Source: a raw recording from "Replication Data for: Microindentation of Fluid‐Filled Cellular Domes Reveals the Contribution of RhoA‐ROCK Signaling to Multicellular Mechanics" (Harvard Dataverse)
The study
The authors indent fluid-filled domes, places where a cultured cell monolayer lifts off the dish, with a micro-tensiometer to probe how RhoA-ROCK signalling affects multicellular mechanics. Cell type and species are not stated; a lab sheet suggests iPSC-derived choroid-plexus-like epithelium (inferred).

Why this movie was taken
It belongs to a permeability assay with 4 kDa dextran, in which nine fields were each recorded twice at '0hr' and twice at '2hr' of Rho activation, with no untreated time-matched control. This is field 6, first of its four recordings, the baseline before Rho activation. Live monolayer, top view, one confocal plane. Grey is 488 nm-excited fluorescence, inferred to be the dextran; darker areas then have less dye in the optical section. There is no cell label, domes are not annotated, and the bright specks are unidentified. 4x/0.2 NA, 3.04 µm/pixel, field 3.1 mm wide. 8 frames, 78 s apart, 0 to 546 s. Time of dextran addition is not recorded; no stimulus is recorded during the movie. Contrast is fixed within the movie, with the brightest specks clipped, so brightness cannot be compared with other movies.

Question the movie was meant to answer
Before Rho activation, how is the dextran signal distributed across the field, and does it change over about 9 min?

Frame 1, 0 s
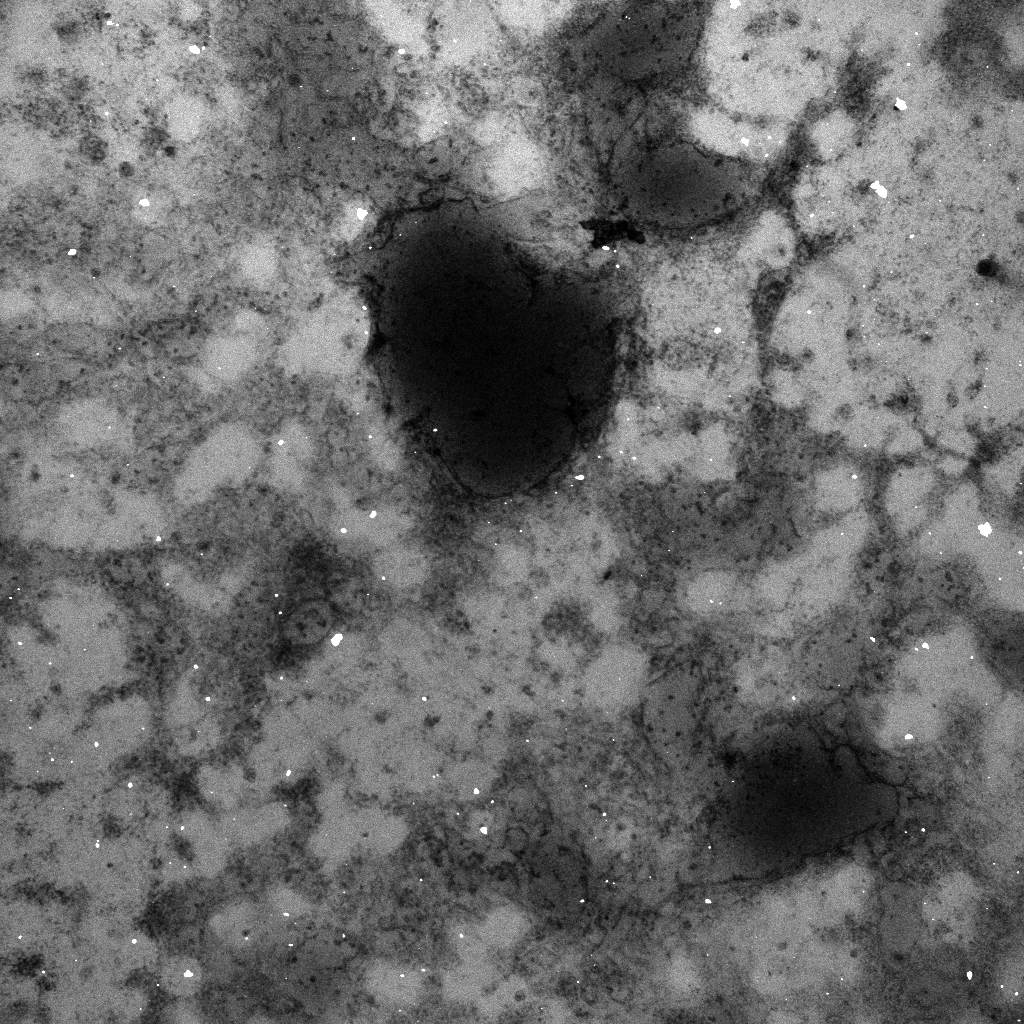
The system is a living epithelial-type sheet whose cells seal to one another with tight junctions and pump ions across themselves. In dome-forming epithelia generally, water follows those ions into the space beneath the sheet, and the trapped fluid lifts cells off the dish into a blister. The seal limits leakage of solutes such as 4 kDa dextran between cells, so dye entry into a dome would report paracellular permeability. RhoA, through ROCK, drives actomyosin contraction, which raises tension in the sheet and can strain junctions. This recording is the baseline before Rho is activated.

At this first time point the dye is already unevenly partitioned. Several rounded territories hold little of it; the largest is roughly 0.8 mm across, far bigger than a cell, with smaller ones nearby and in the lower part of the field. Their smooth, graded interiors and thin, darker, creased margins suggest domes whose lumens exclude dextran, with folded cells at their edges. Thick cell mounds that displace dye from the optical plane could look similar. Elsewhere, dye-rich patches lie between darker, mottled strands, probably medium among raised or piled cells, though dye beneath a leaky sheet is possible. One frame shows exclusion, not its rate of loss.

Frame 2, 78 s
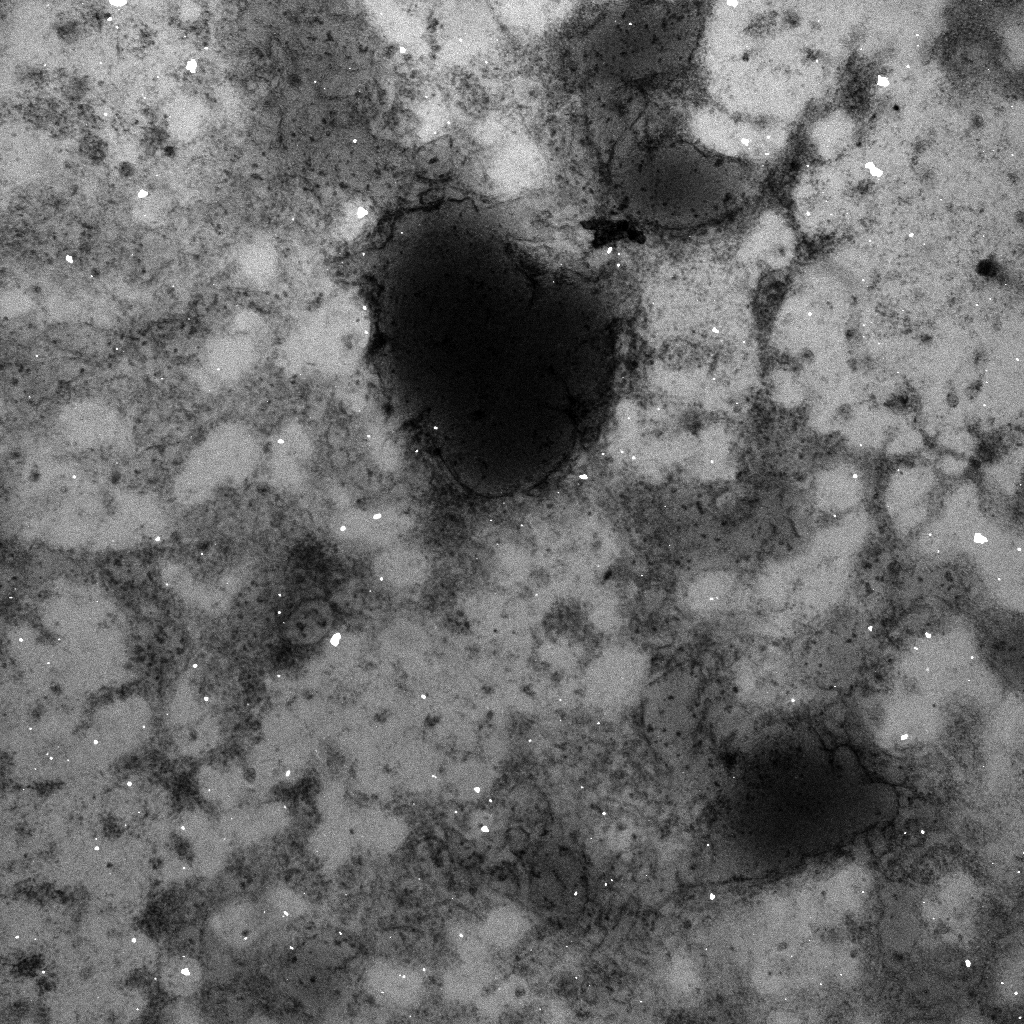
The sheet holds its dye partition over this first 78 s. The large presumed dome and its two smaller neighbours remain dextran-poor, with the same outlines and creased margins, so they show no sign of swelling, collapsing or filling with dye.

That persistence is informative: a 4 kDa dextran free in water would be expected to spread roughly 150 µm in this time, enough to blur the sharp edges. Something therefore probably restricts exchange there, either a sealed epithelium around a fluid lumen or a solid cell mass displacing dye; this interval cannot separate them.

Three bright clumps in the upper right and near the right edge shift by about 30 to 90 µm, while the folds and most other specks stay put and specks elsewhere move in different directions. These are probably loose particles carried by slow currents in the medium, not migrating cells. The dye-rich areas do not gain signal; they are about 1% dimmer, so nothing here suggests dextran accumulation.

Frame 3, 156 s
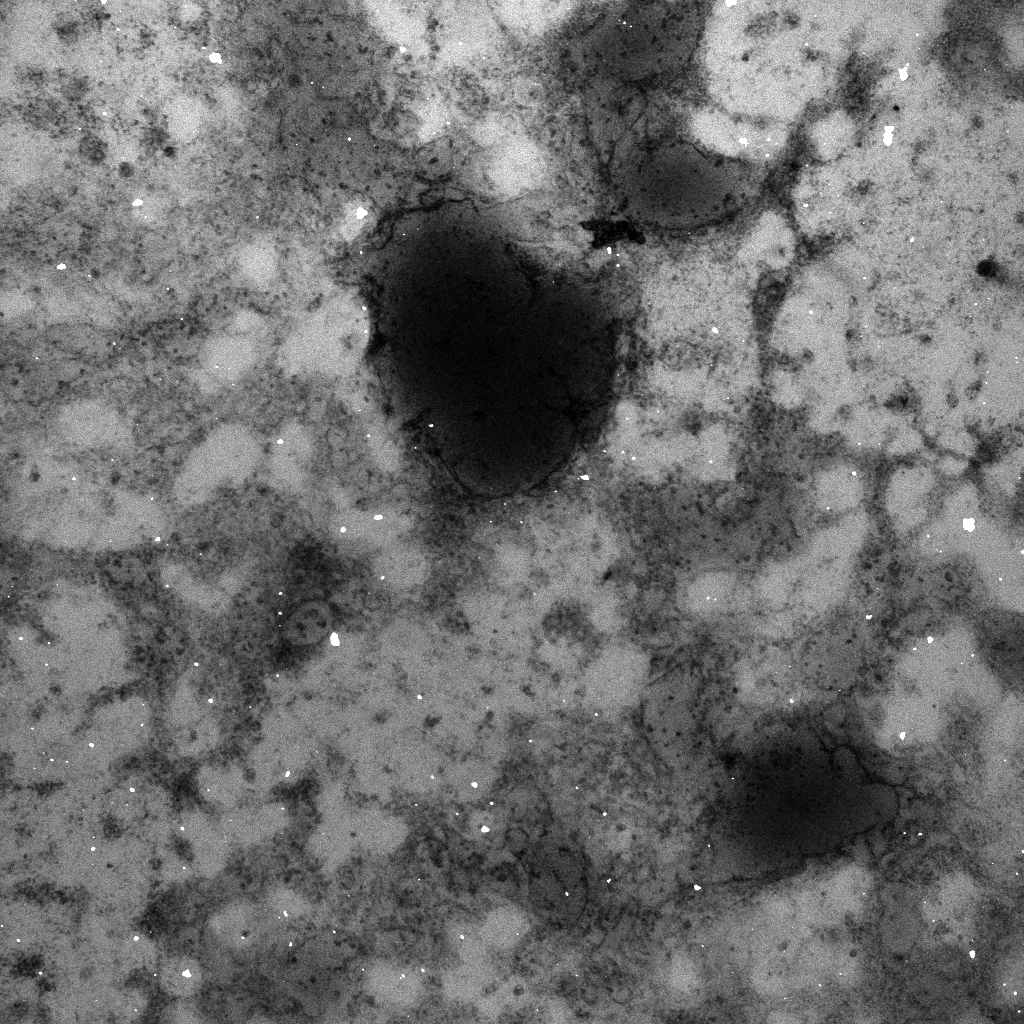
The sheet keeps its dye partition through a second interval. The large presumed dome and the two smaller ones have the same outlines and creases, and the mottled strands between dye-rich patches have not reorganised. Over 156 s, free 4 kDa dextran should spread about 200 µm, roughly the radius of the smaller domes, so their persistently dark centres strengthen the case for restricted exchange. A sealed lumen and a solid cell mass still fit equally well.

The medium, by contrast, is moving. Some bright clumps travel 50 to 115 µm, one turning as it goes, at up to about 1.45 µm/s. That is far faster than epithelial cells crawl, and the directions differ across the field, so slow convection carrying loose debris is likely. Other specks, including some at the dome margins, stay put and are probably stuck to cells.

The whole field brightens by about 3% in this step, and neighbouring fields of the same run step up in the same cycle, so a shared change in illumination or detection is likelier than dye gain by these cells. The presumed domes brighten slightly more, by about 5%; that excess is too small to tell dye entry from background haze.

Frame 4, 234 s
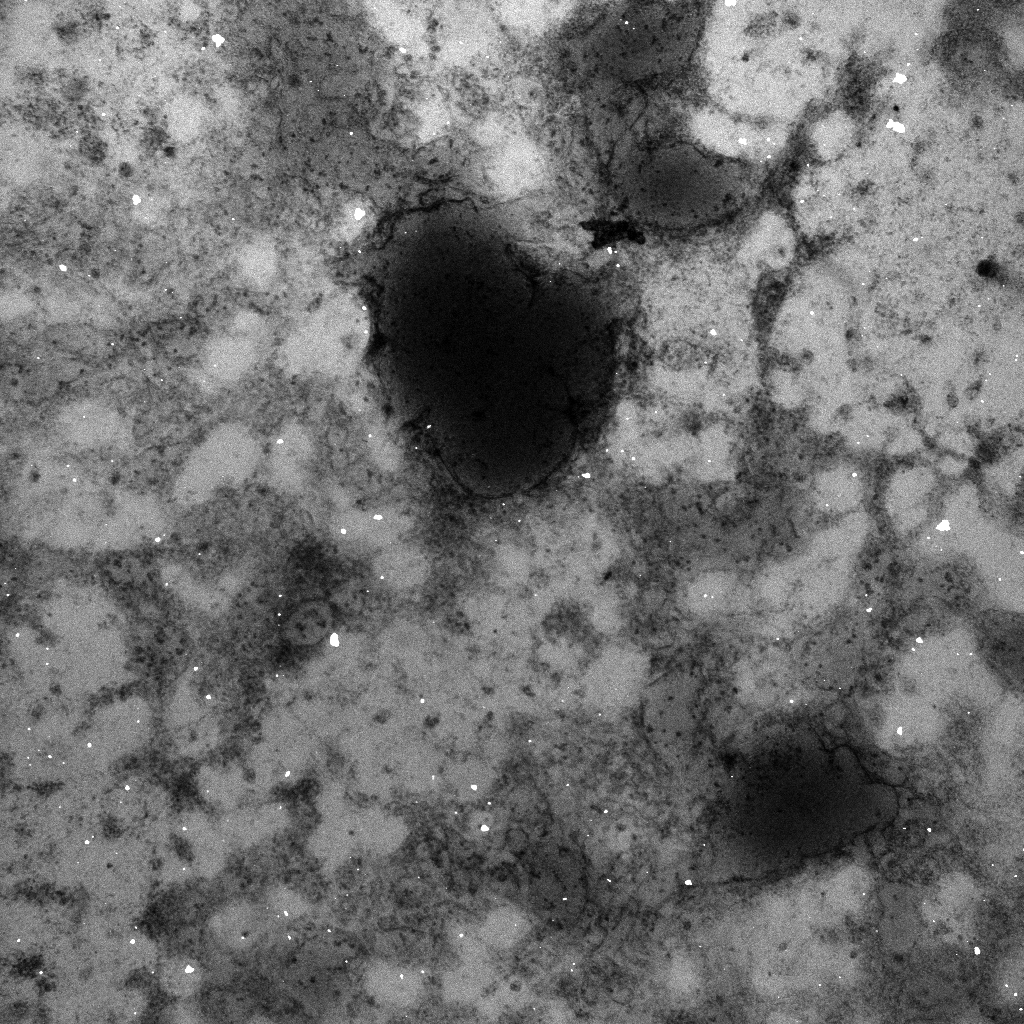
The sheet still holds dextran out of its presumed domes at 234 s, with no visible swelling, collapse or refolding. Their smooth shading also stays put: each is darkest inside and grades toward its margin, and that gradient has moved inward by no more than several micrometres. A free diffusion front would advance much further, so the shading more likely reflects shape, with a curved roof leaving varying amounts of dyed medium within a thick optical section. A rounded cell mound could shade similarly.

Lack of filling does not mean zero permeability. If the paracellular permeability were about 10⁻⁶ cm/s and a dome about 100 µm tall (both guesses), its lumen would gain only a few percent by now. Measured values differ widely: about 2 × 10⁻⁸ cm/s for 4 kDa dextran in one cultured epithelium (PMC8346120), but 1.4 to 4.6 × 10⁻⁵ cm/s for markers of 0.4 to 500 kDa across cultured porcine choroid plexus (PMC1774582). Leakage at the upper values would have begun to fill such domes visibly, so a gross breach or a very leaky sheet is unlikely, if the lumens are dye-poor fluid.

The medium keeps drifting past this static sheet: one large clump near the right edge travels about 80 µm and another, higher up, turns, while neighbouring specks stay fixed, probably attached to cells.

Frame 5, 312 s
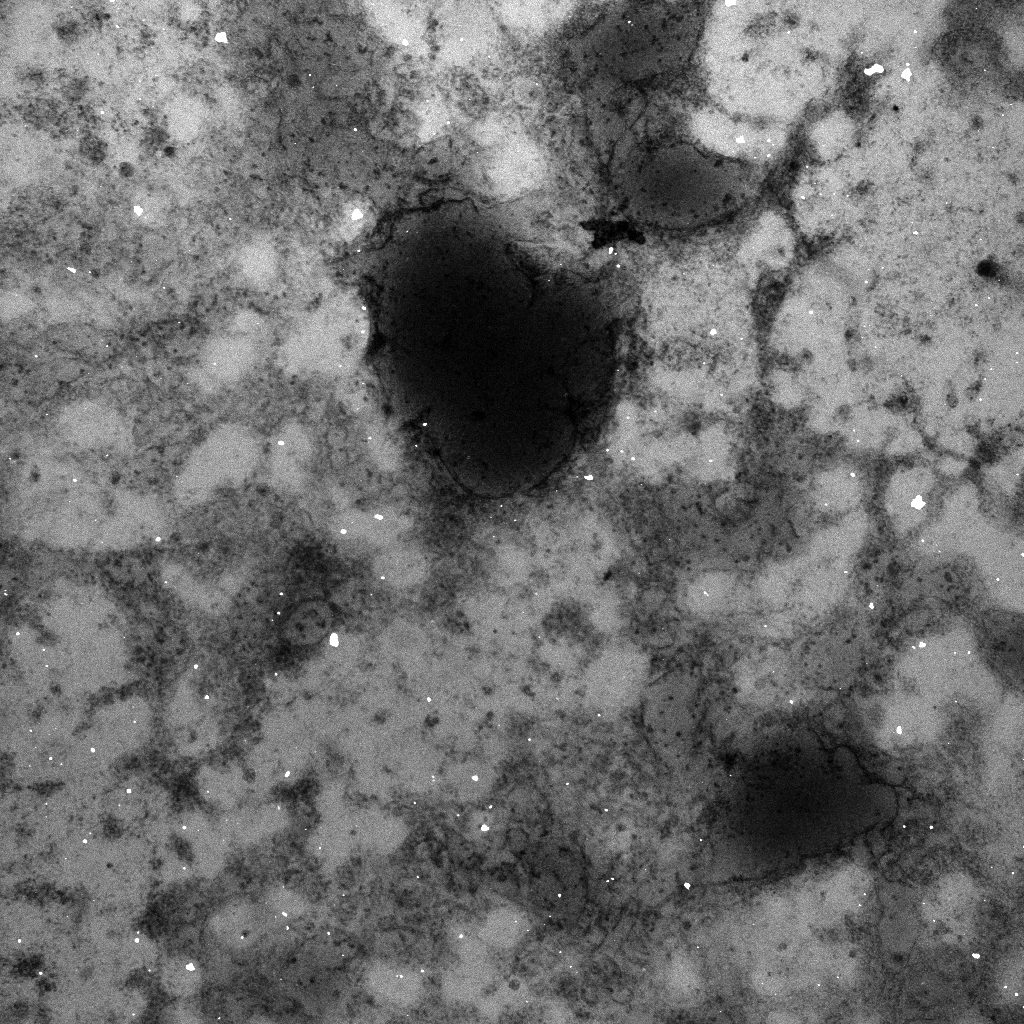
The sheet keeps its three clear presumed domes intact and dextran-poor at 312 s, with unchanged margins and shading; the creases at their edges lie within about 2 µm of where they began. In another dome-forming epithelium, actomyosin in stretched cells helps stabilise domes, which can still swell or shrink slowly (PMC10690596). No fluctuation large enough to shift the margins appears here, though a small height change would not show from above.

The surrounding sheet is equally quiet. A mottled oval beside the largest dome, about 150 µm across, keeps its outline and internal texture, so nothing suggests that a small blister has flattened or that cells have resettled there. It is probably a patch of raised or piled cells. The field is about 1% dimmer than one step earlier, which gives no sign of dye gain.

The medium still drifts past these fixed structures, and faster than before in places: the large right-hand clump moves about 105 µm, roughly 1.35 µm/s, while an elongated clump higher up moves about 185 µm, near 2.4 µm/s.

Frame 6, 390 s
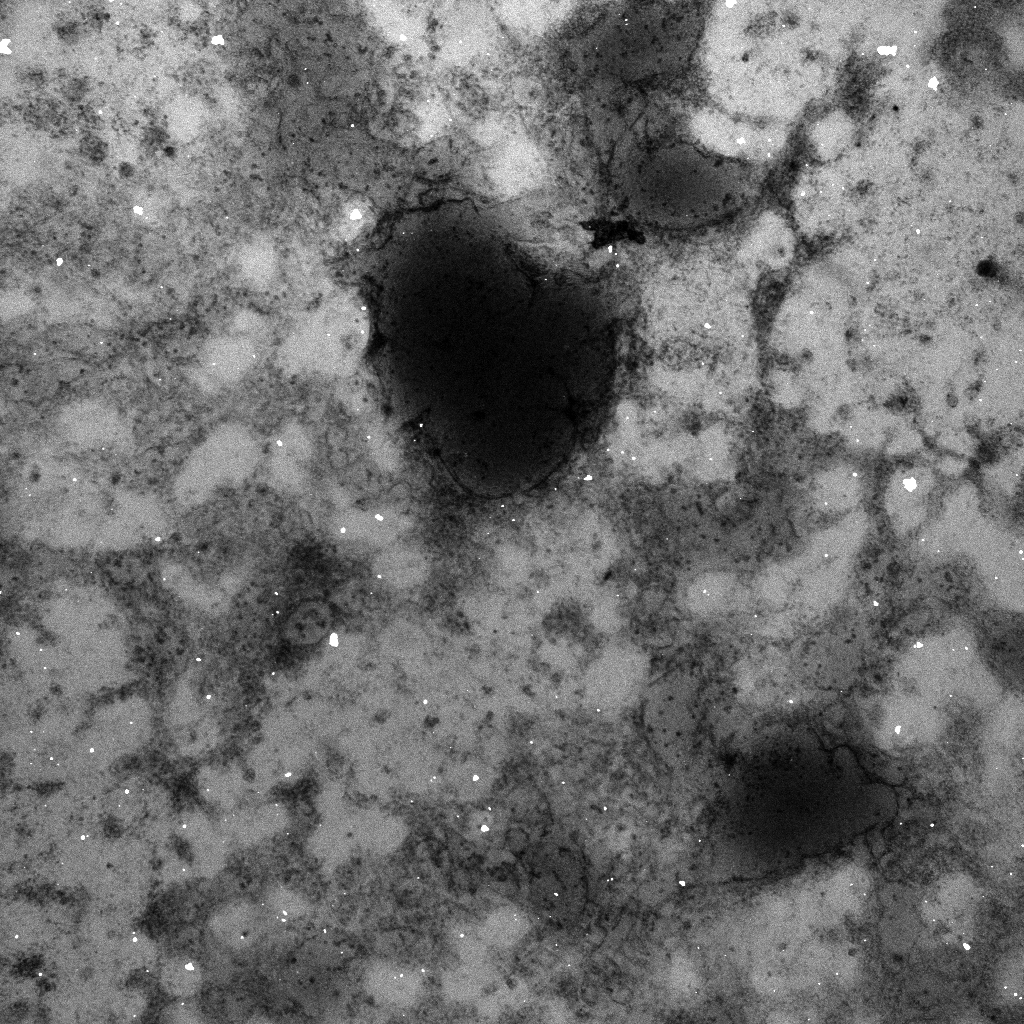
The sheet keeps dextran out of its three clear presumed domes through 390 s, with unchanged margins, creases and shading. Free dye should by now have spread roughly 330 µm, approaching the radius of even the largest dome, so its dark centre also argues for restricted exchange, by either a sealed lumen or a cell mass.

The mottled oval beside the largest dome is unchanged, as are the strands and dye-rich patches around it. Cells in a living sheet can rearrange over tens of minutes to hours, so a fixed pattern over six and a half minutes is expected even if they are motile; it shows only that no abrupt detachment or local collapse is under way.

The currents persist but vary: the large right-hand clump moves only about 60 µm, near 0.75 µm/s, while two clumps higher up move about 70 to 90 µm on diverging paths. This suggests unsteady convection in the medium rather than directed cell movement.

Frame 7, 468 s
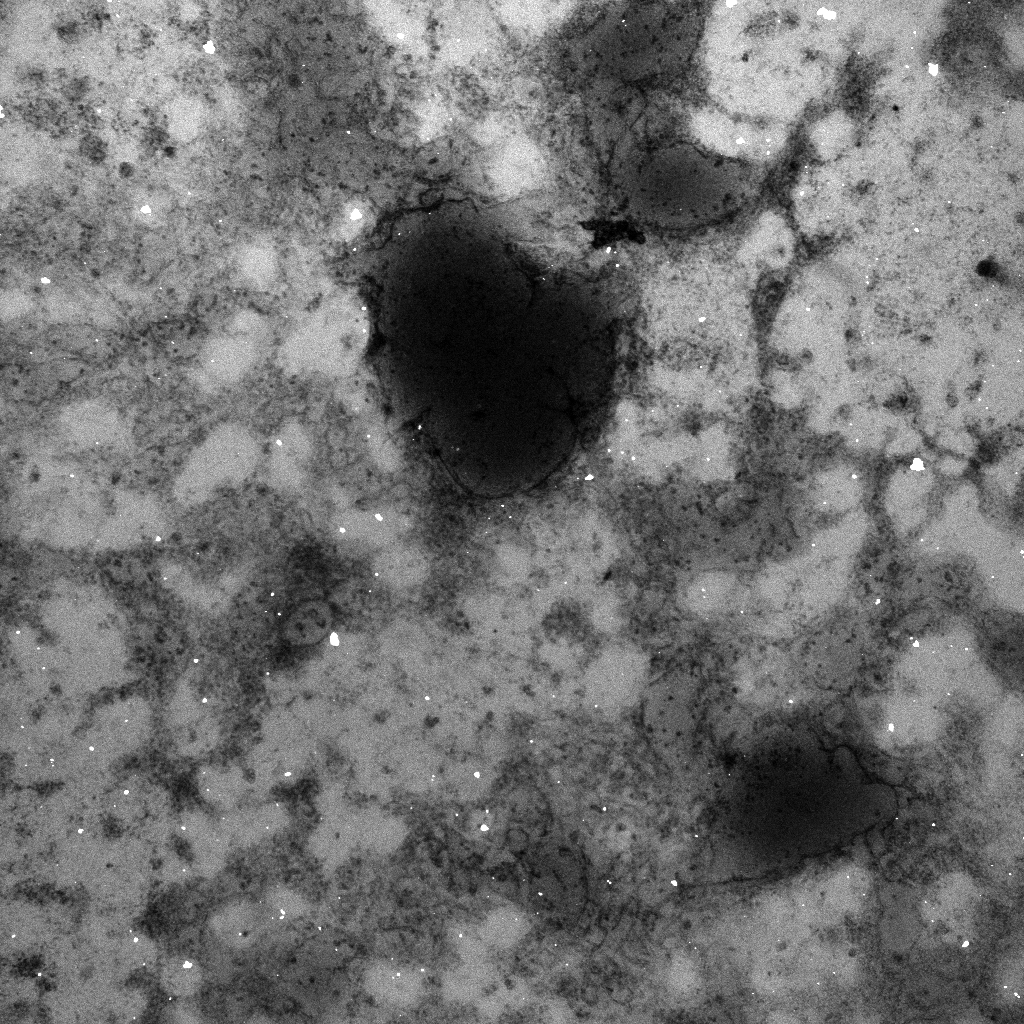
The sheet keeps dextran out of its three clear presumed domes at 468 s, with their outlines, creases and shading unchanged. Stable outlines do not mean that the cells have stopped moving fluid. Rates differ widely among epithelia: a slow one might move about 10 µm of fluid height per hour (a guess), while cultured porcine choroid plexus secretes about 48 µl/cm²/h, equal to 480 µm per hour, toward its apical side (PMC1774582). Unbalanced pumping into a dome would thus add roughly 1 to 60 µm by now. The low end could be missed from above; the high end would probably reshape the domes. The baseline argues against abrupt collapse, a gross leak or fast net filling, but cannot tell balanced pumping and leakage from slow filling. If the cells are choroid-plexus-like and apical side up, their usual secretion would run into the medium, so what fills the domes is unclear.

The field brightens by about 2% in this step, again together with neighbouring fields, so dye gain by this sheet is not implied.

The medium still moves unevenly: the large right-hand clump travels about 60 µm, while an elongated clump near the upper edge travels about 215 µm (2.8 µm/s), if it is the same one. Most specks on the dome margins stay fixed, but one on the lower flank of the largest dome has crept outward by about 50 µm since the start.

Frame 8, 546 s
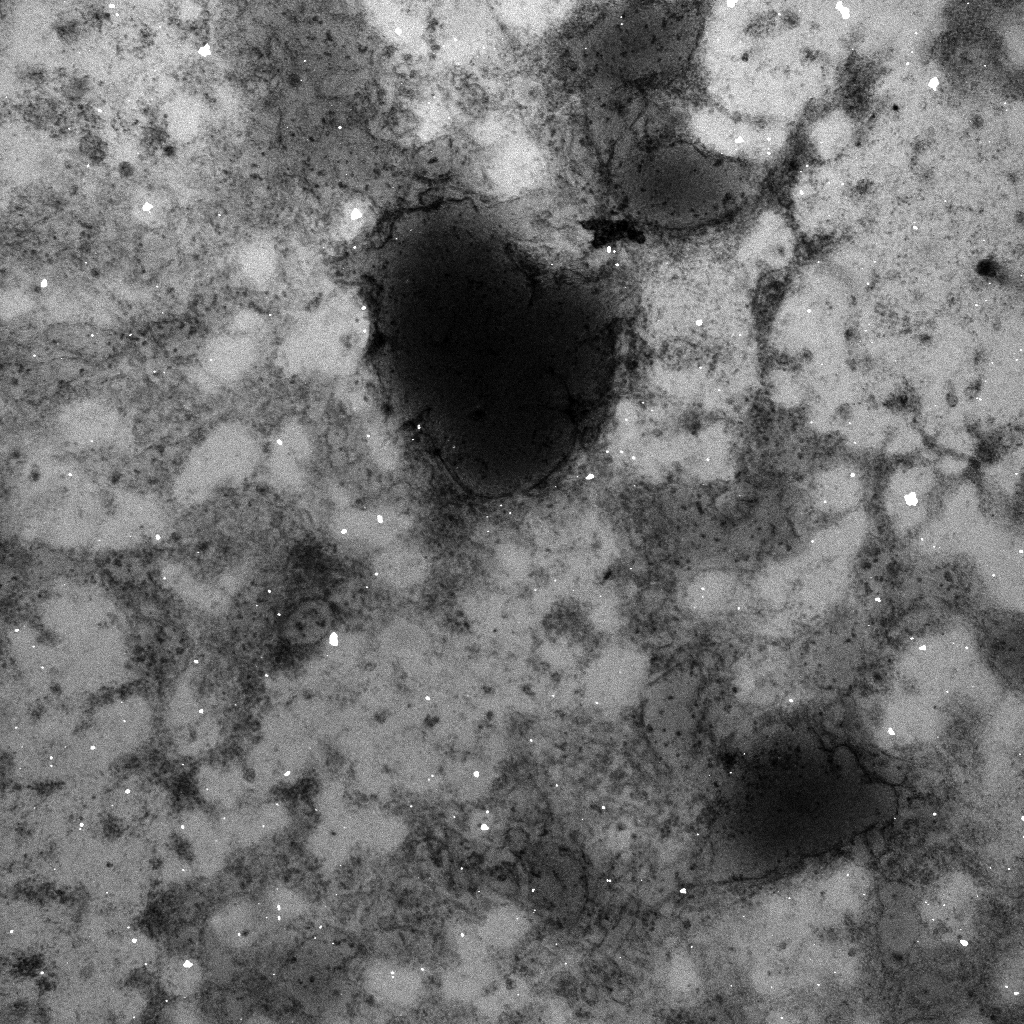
The sheet ends this 9 min baseline still keeping most dextran out of its three clear presumed domes, with no visible swelling or collapse. Free dye should by now have spread about 390 µm, close to the largest dome's radius, yet its centre stays dark. If medium overlies the domes, dye would need to cross far less distance vertically, so sideways diffusion was a lenient test. Restricted exchange is the likely explanation, but a sealed lumen and a solid cell mass remain unresolved.

The dome interiors are 8 to 10% brighter than at the start, against 4 to 5% for the dye-rich sheet around them. The excess equals only 0.6 to 2.5% of the surrounding signal, and most of it was present by 156 s. Slow dextran entry could produce it, but so could more haze from the dyed medium or a change in detector background.

The mottled oval beside the largest dome is unchanged. The large right-hand clump travels about 105 µm, from a dark strand across a dye-rich patch, while both stay put. It probably drifts in medium above the sheet.

The baseline is therefore stable in structure, but slow leakage is not excluded. Without an untreated control, dye gained by 2 h could not be credited to Rho alone.

